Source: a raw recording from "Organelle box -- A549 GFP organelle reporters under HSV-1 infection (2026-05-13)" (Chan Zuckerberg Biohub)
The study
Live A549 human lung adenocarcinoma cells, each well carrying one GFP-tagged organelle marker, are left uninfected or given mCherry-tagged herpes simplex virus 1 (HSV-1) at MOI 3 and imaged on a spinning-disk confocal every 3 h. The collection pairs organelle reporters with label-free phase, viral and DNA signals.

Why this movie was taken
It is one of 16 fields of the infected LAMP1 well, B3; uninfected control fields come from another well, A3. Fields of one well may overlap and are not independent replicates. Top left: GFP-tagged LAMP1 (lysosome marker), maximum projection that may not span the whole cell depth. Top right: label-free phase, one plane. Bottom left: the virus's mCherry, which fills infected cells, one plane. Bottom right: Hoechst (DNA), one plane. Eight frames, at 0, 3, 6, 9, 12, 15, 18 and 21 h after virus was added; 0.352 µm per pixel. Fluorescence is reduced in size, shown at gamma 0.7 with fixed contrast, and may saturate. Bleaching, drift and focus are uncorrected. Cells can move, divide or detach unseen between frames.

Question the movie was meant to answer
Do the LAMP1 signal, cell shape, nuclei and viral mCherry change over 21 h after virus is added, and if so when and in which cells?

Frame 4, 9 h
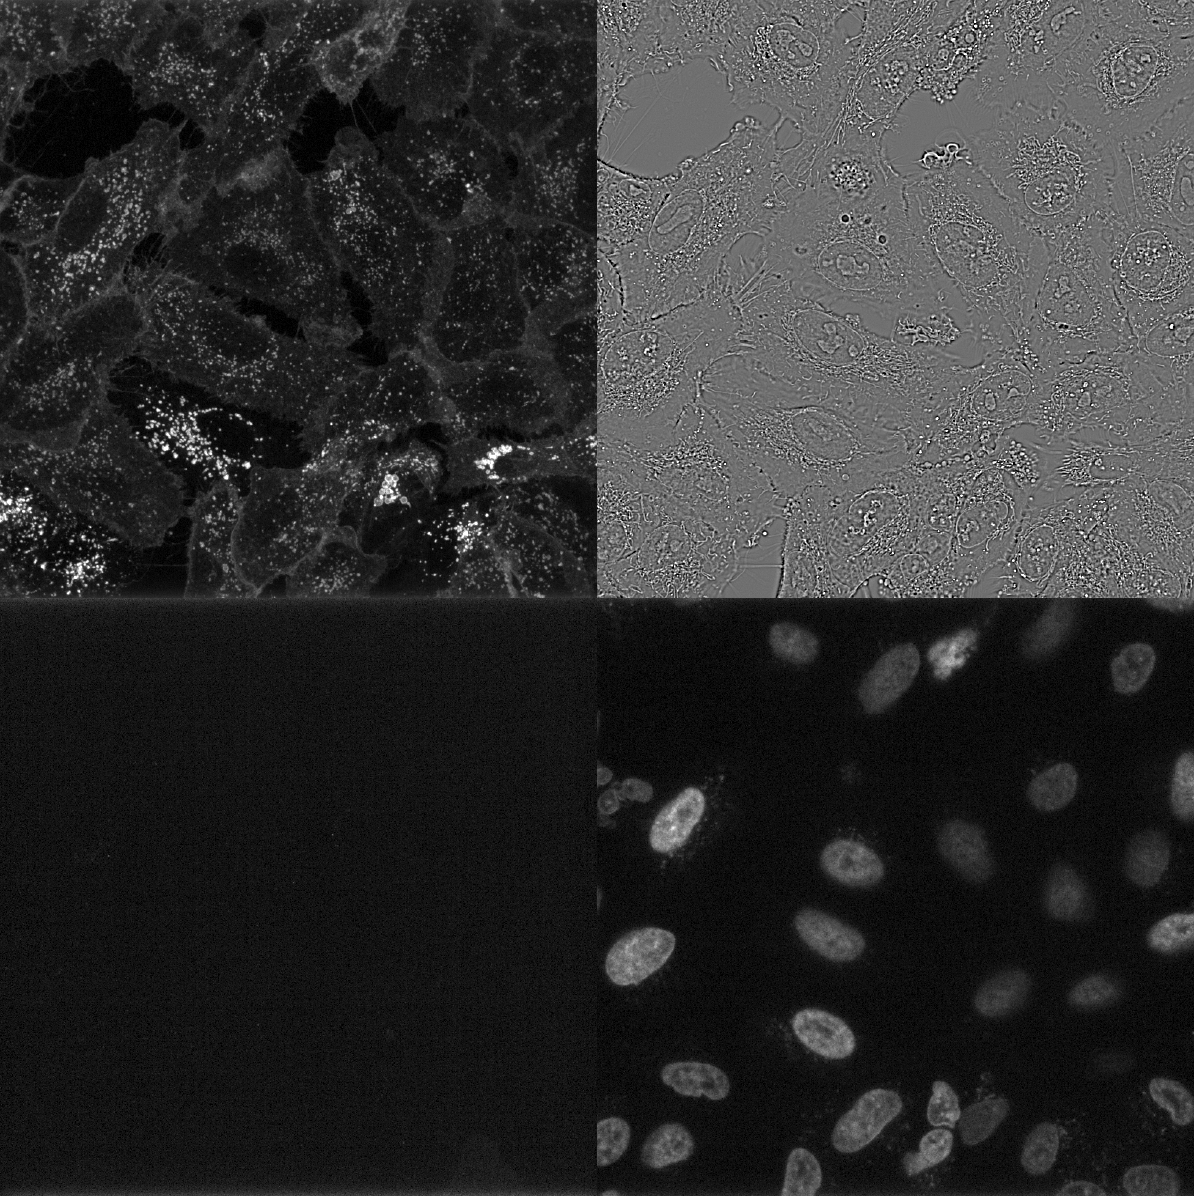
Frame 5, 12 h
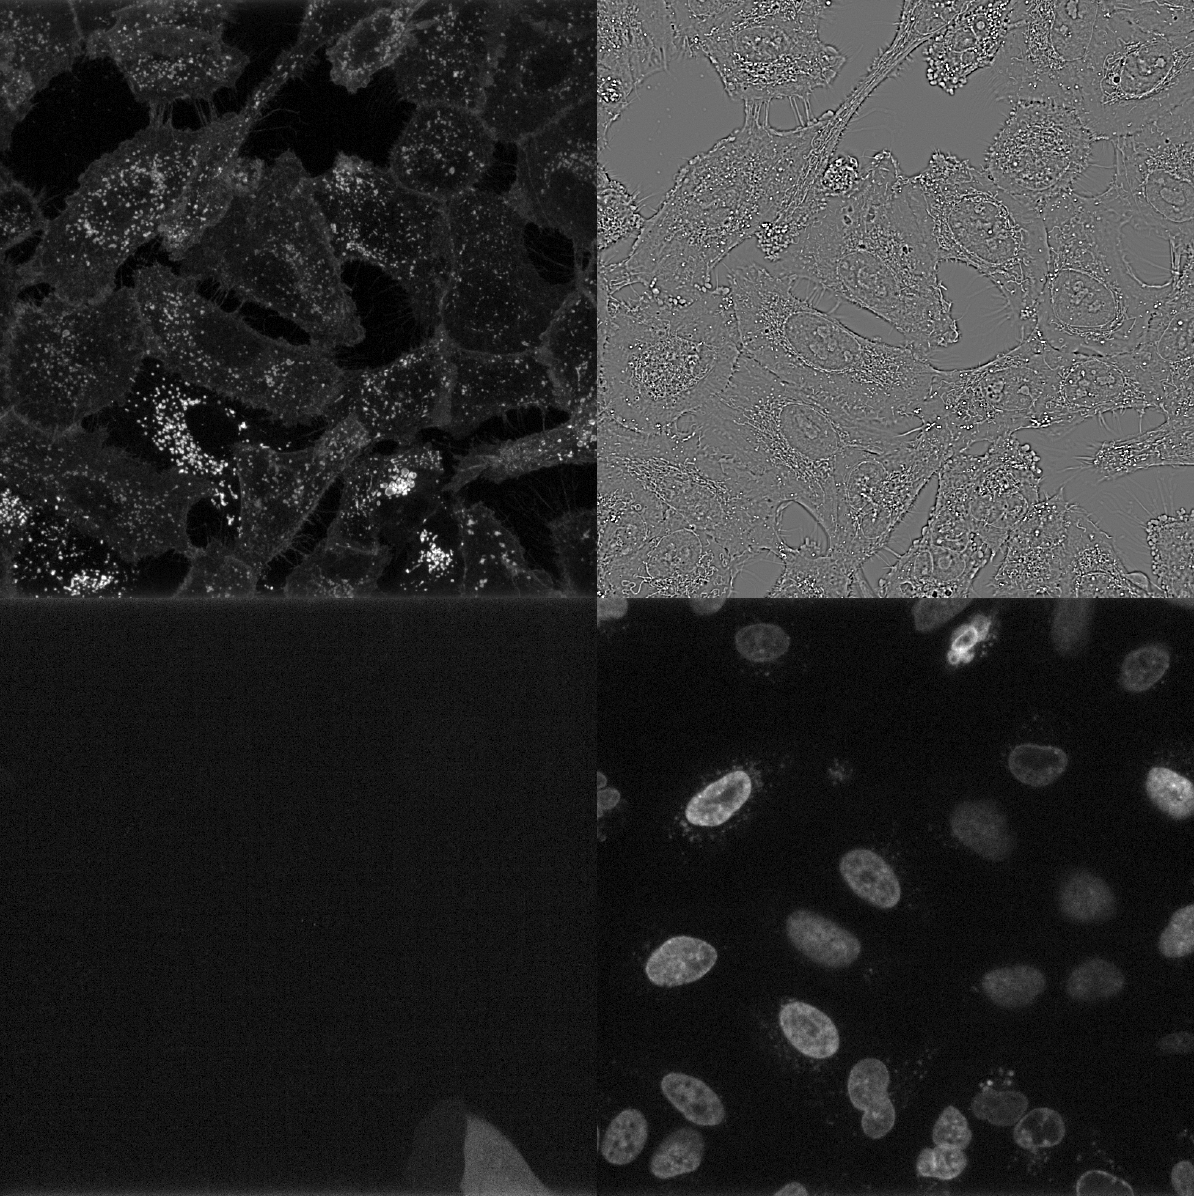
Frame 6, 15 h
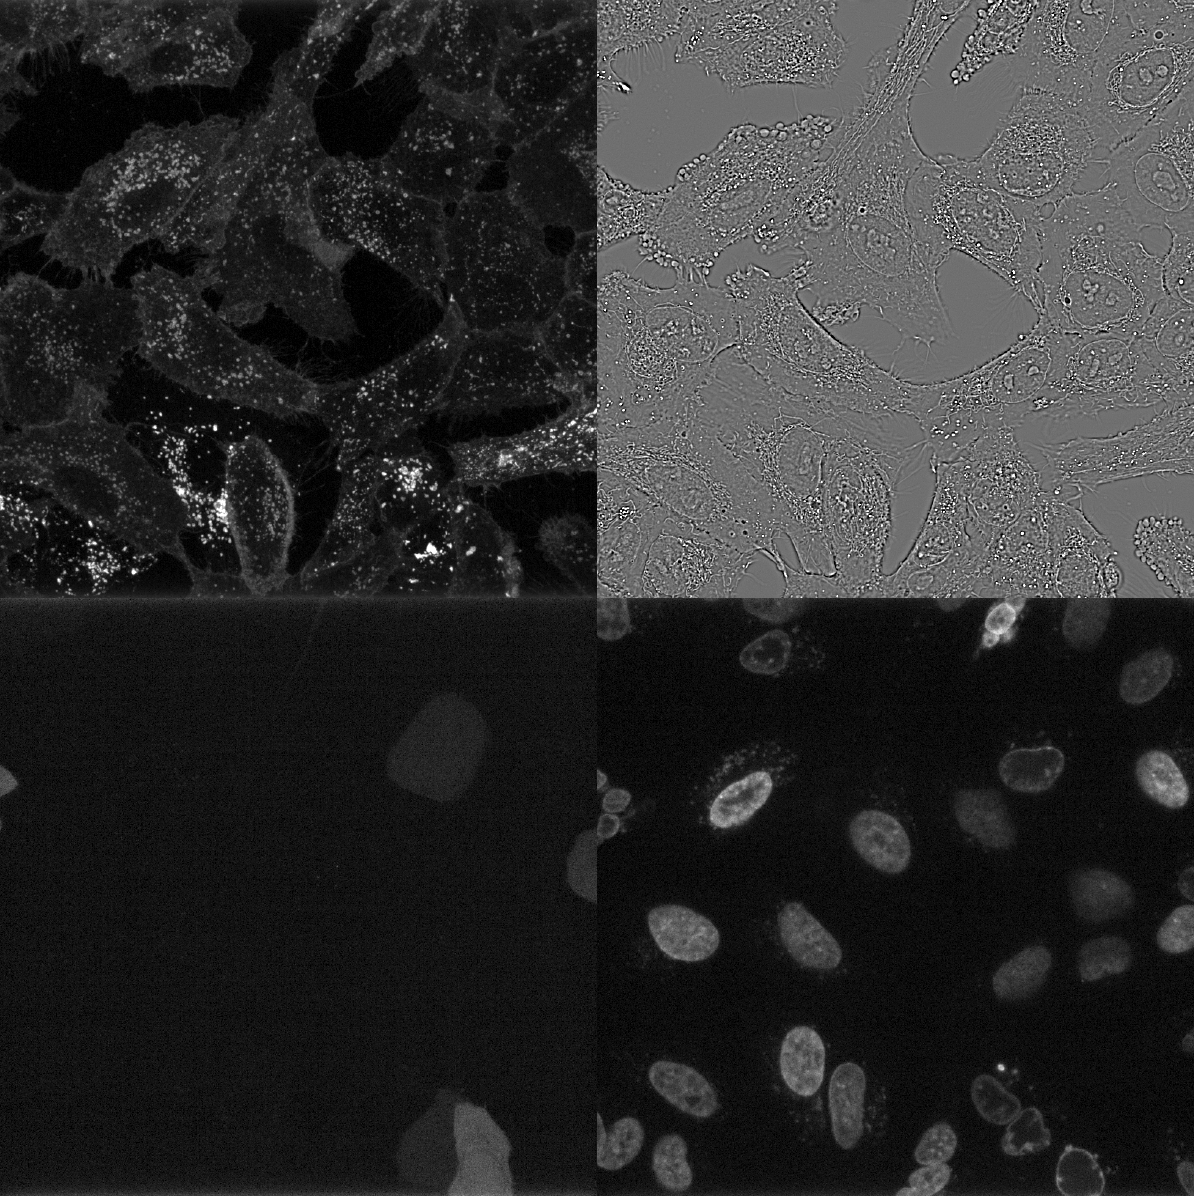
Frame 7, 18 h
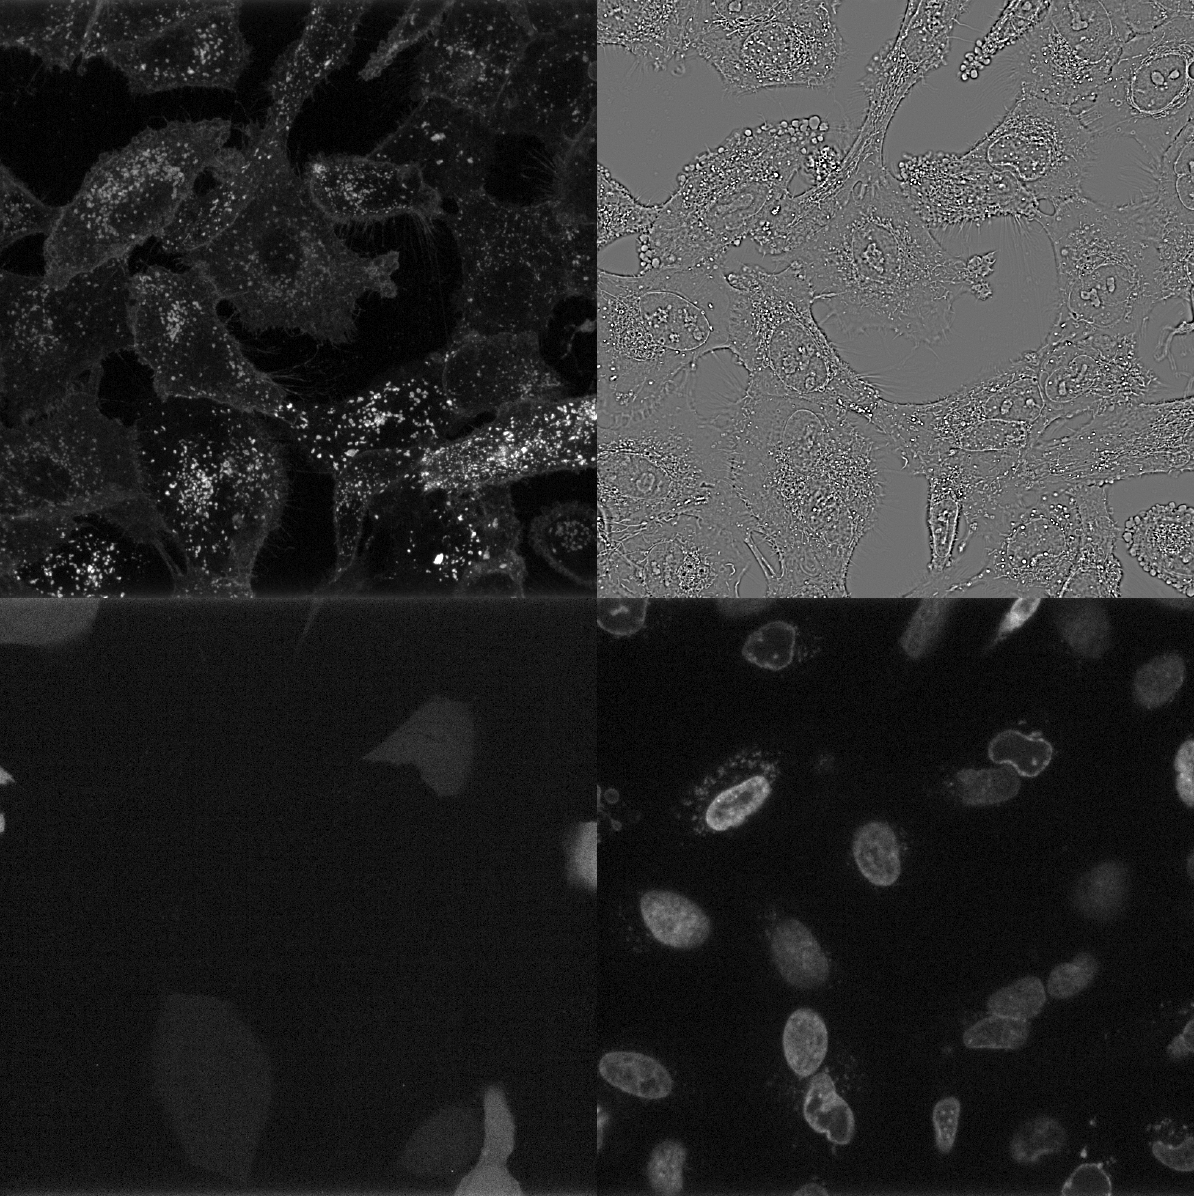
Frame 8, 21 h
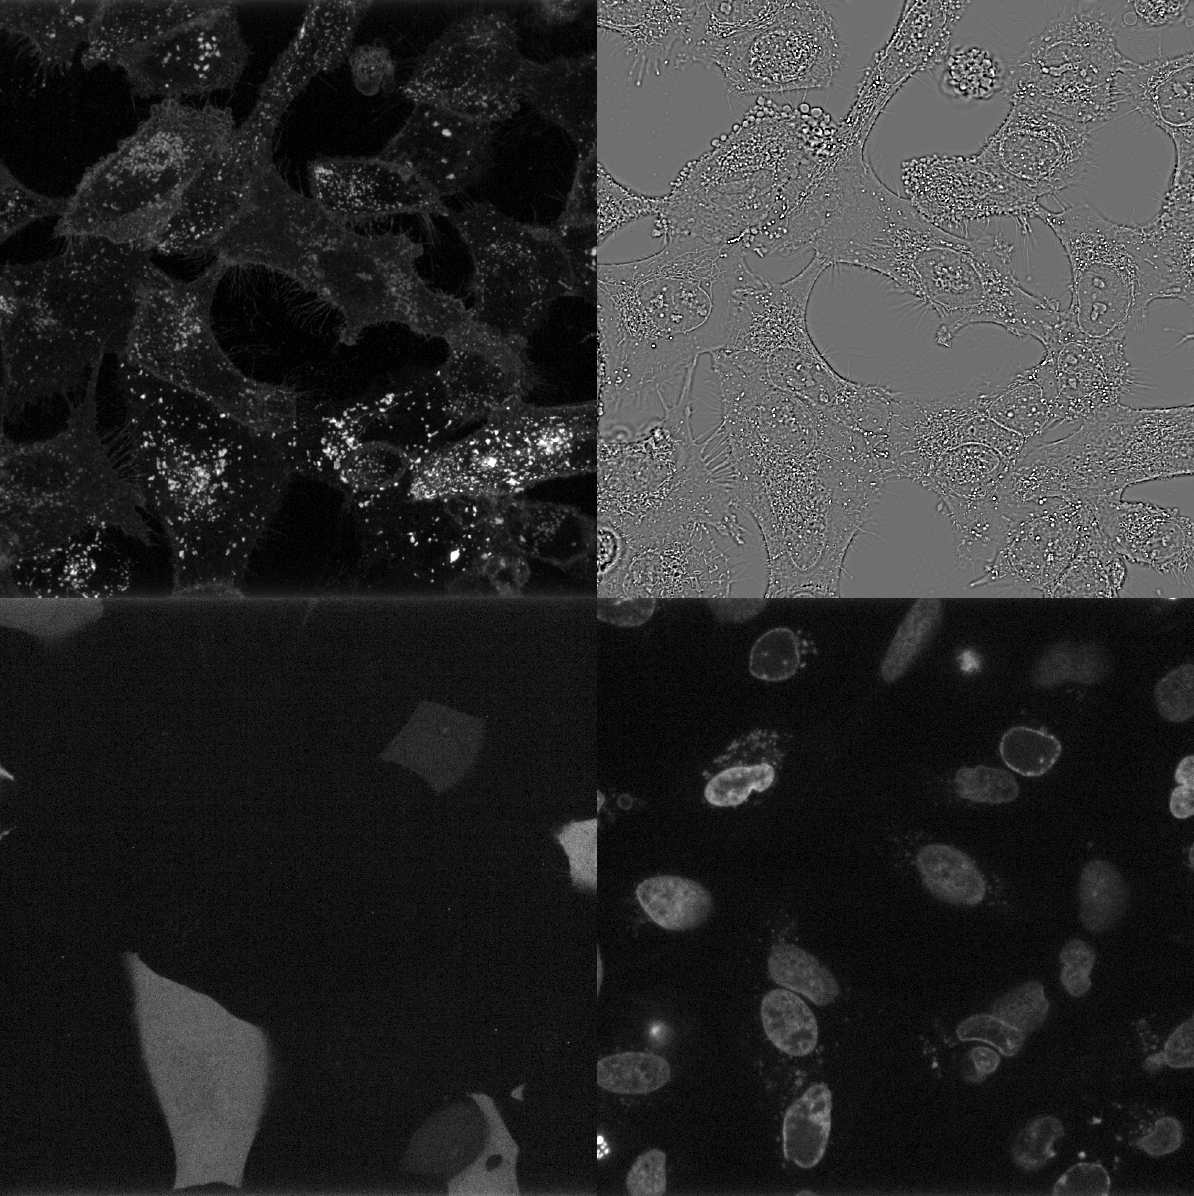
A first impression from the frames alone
Probable virus-induced fusion, with two nuclei in different states in one mCherry-positive outline. Seen: neither neighbour has mCherry at 15 h. At 18 h one even, faint signal fills a single outline around both nuclei, and at 21 h it is about sevenfold brighter with two LAMP1 pools merged into one. One nucleus stays smooth with visible nucleoli while the other is rimmed and hollow. Established: HSV-1 glycoproteins can fuse cells. Inference: fusion may share reporter and lysosomes while viral replication stays confined to one nucleus, so the second nucleus would be in infected cytoplasm before being remodelled. Overlapping cells, or two independent infections at equal level, remain possible.

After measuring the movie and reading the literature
Two infected cells merge, nuclei out of step
Two neighbouring lung cells exposed to herpes virus appear to merge and share the virus's red reporter evenly, yet at 18 and 21 h one nucleus is hollowed and rimmed while the other is not.

The tests that would settle this (fusion-null virus, photobleaching, membrane z-stack, ICP8 stain) cannot be run on these files. Fusion and unequal nuclei are therefore inferred from images; viral cause and confinement of replication are untested.

HSV-1 can fuse cells so that their nuclei share one cytoplasm. In one pair here, a cell with low LAMP1 haze and bright lysosomes keeps a sharp border from 3 to 15 h. At 15 h a hazy spindle cell lies beside it, neither with mCherry above background. At 18 h one outline surrounds both nuclei at an even, low level; at 21 h it is 8.2-fold brighter and still even. Profiles across both nuclei have no step, whereas two touching positive cells nearby keep a several-fold step over 9 h. LAMP1 haze still differs threefold at 18 h and is equal at 21 h. Slow mixing of membrane material after recent fusion explains this; overlap at 18 h is a rival. In B_3_9 a positive cell and a negative neighbour become one outline with 2.4-fold area and 30% lower mean mCherry, though total signal rose 1.7-fold.

The nuclei differ. The lower one acquires a rim (0.89, 1.20, 1.45 at 15, 18, 21 h); the upper stays near 1.05. Rimming matches known chromatin displacement by replication compartments (PMC6832731). The upper nucleus may be changing by 21 h: dark fraction 0.19 against 0.04 at 18 h, but 0.10–0.12 earlier, so this is weak.

How general is it? Across four infected fields of one well, 15 of 19 even-mCherry pairs were mismatched about rim 1.2; these are repeated views of about nine outlines, some marginal and some perhaps binucleate before infection. Only 7 of 174 uninfected nuclei exceed 1.2. Two measurements narrow the claim. A smooth nucleus is ordinary in positive single-nucleus outlines, 17 of 46. And pairs differ as much as random positive nuclei, 0.43 against 0.44. Sharing cytoplasm thus shows no synchronising effect, but nothing peculiar to fusion is shown. Of two clear joins, one was mismatched at first view and one was not.

Projection, single planes and 3 h gaps could hide overlap or the fusion moment; they do not readily explain even mCherry in both frames.

No paper accompanies the data. The nearest opened work, PMC10675736, shows fixed HSV-1 syncytia in Vero cells; PMC12499918 separates fusion from replication. What remains new is following nuclear state live through one apparent fusion. Ten keyword searches do not establish absence from print. The fusion is ordinary; the mismatch is a modest lead.

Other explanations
1. Overlapping unfused cells (about 10%). For: 3-fold haze difference at 18 h, haze beyond the outline on the right, single-plane mCherry. Against: no mCherry step in either frame; haze equal at 21 h.
2. Two independent infections at equal level (about 6%). Against: they must match at about 6 and again at about 50 units, and the neighbouring touching pair does not match.
3. Binucleate from failed division (about 2%) for this pair. Against: two cells with distinct haze and separate nuclei at 9–15 h. Not excluded for several other mismatched outlines, especially in B_3_3.
4. Asymmetry from focal plane or nucleus shape: contributes perhaps 15%. Against: two frames; 7 of 174 uninfected nuclei exceed 1.2.
5. Fusion by a non-viral cause: not excluded.

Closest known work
Nearest opened: PMC10675736 (passages): HSV-1 isolates in Vero cells fixed at 24 h, ZO-1 plus Hoechst; one strongly syncytial, one with only little membrane fusion. Same: HSV-1-infected cells fuse into multinucleate cells. Differs: fixed, no per-nucleus state in the passages read.
PMC12499918 (passages): syncytial glycoprotein mutants; gK mutants form syncytia under foscarnet, without genome replication. Differs: Vero, static counts.
PMC6832731 (passages): chromatin marginalisation accompanies replication-compartment growth; explains the rimmed nucleus. Not about fused pairs.
PMC13556964 (passages): review of syncytium-forming HSV-1.
PMC9431706 (opened): no match for fusion, syncyt or multinucle.
Not opened, abstracts only: PMC4431828 (VZV protein transfer to axons), PMC9241892 (superinfection exclusion).
Left as new: per-nucleus state followed live through one apparent fusion, with a small count of mismatched nuclei.

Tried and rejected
- Earlier wording 'fusion in 3 of 3 other fields' and 'at least 3 h before the other begins to change' was too wide; withdrawn.
- 20th-percentile haze boxes were confounded by puncta at 21 h; replaced by median filter plus opening.
- Upper-nucleus segmentation at 18 h merged with its neighbour; redone.
- Independence test: 15 mismatched against 9.1 expected from the frame pools, but rows repeat the same outlines and pools are small, so no significance is claimed.
- Some rows are marginal (1.23 against 1.17; 1.17 against 1.52). One B_3_5 lower-left pair lies in an outline that splits at 21 h.
- Processing: maximum projection of GFP can overlay cells and could mimic merged lysosomes; single-plane mCherry can miss a cell above or below, and single-plane Hoechst can miss a rim. No averaging was used. Smoothing over 4 px could hide a very fine boundary but not the several-fold step in the control pair. Gamma was inverted; the 21 h outline averages about 77 grey levels, so it is unsaturated. The 3 h excerpting leaves the fusion moment unseen.

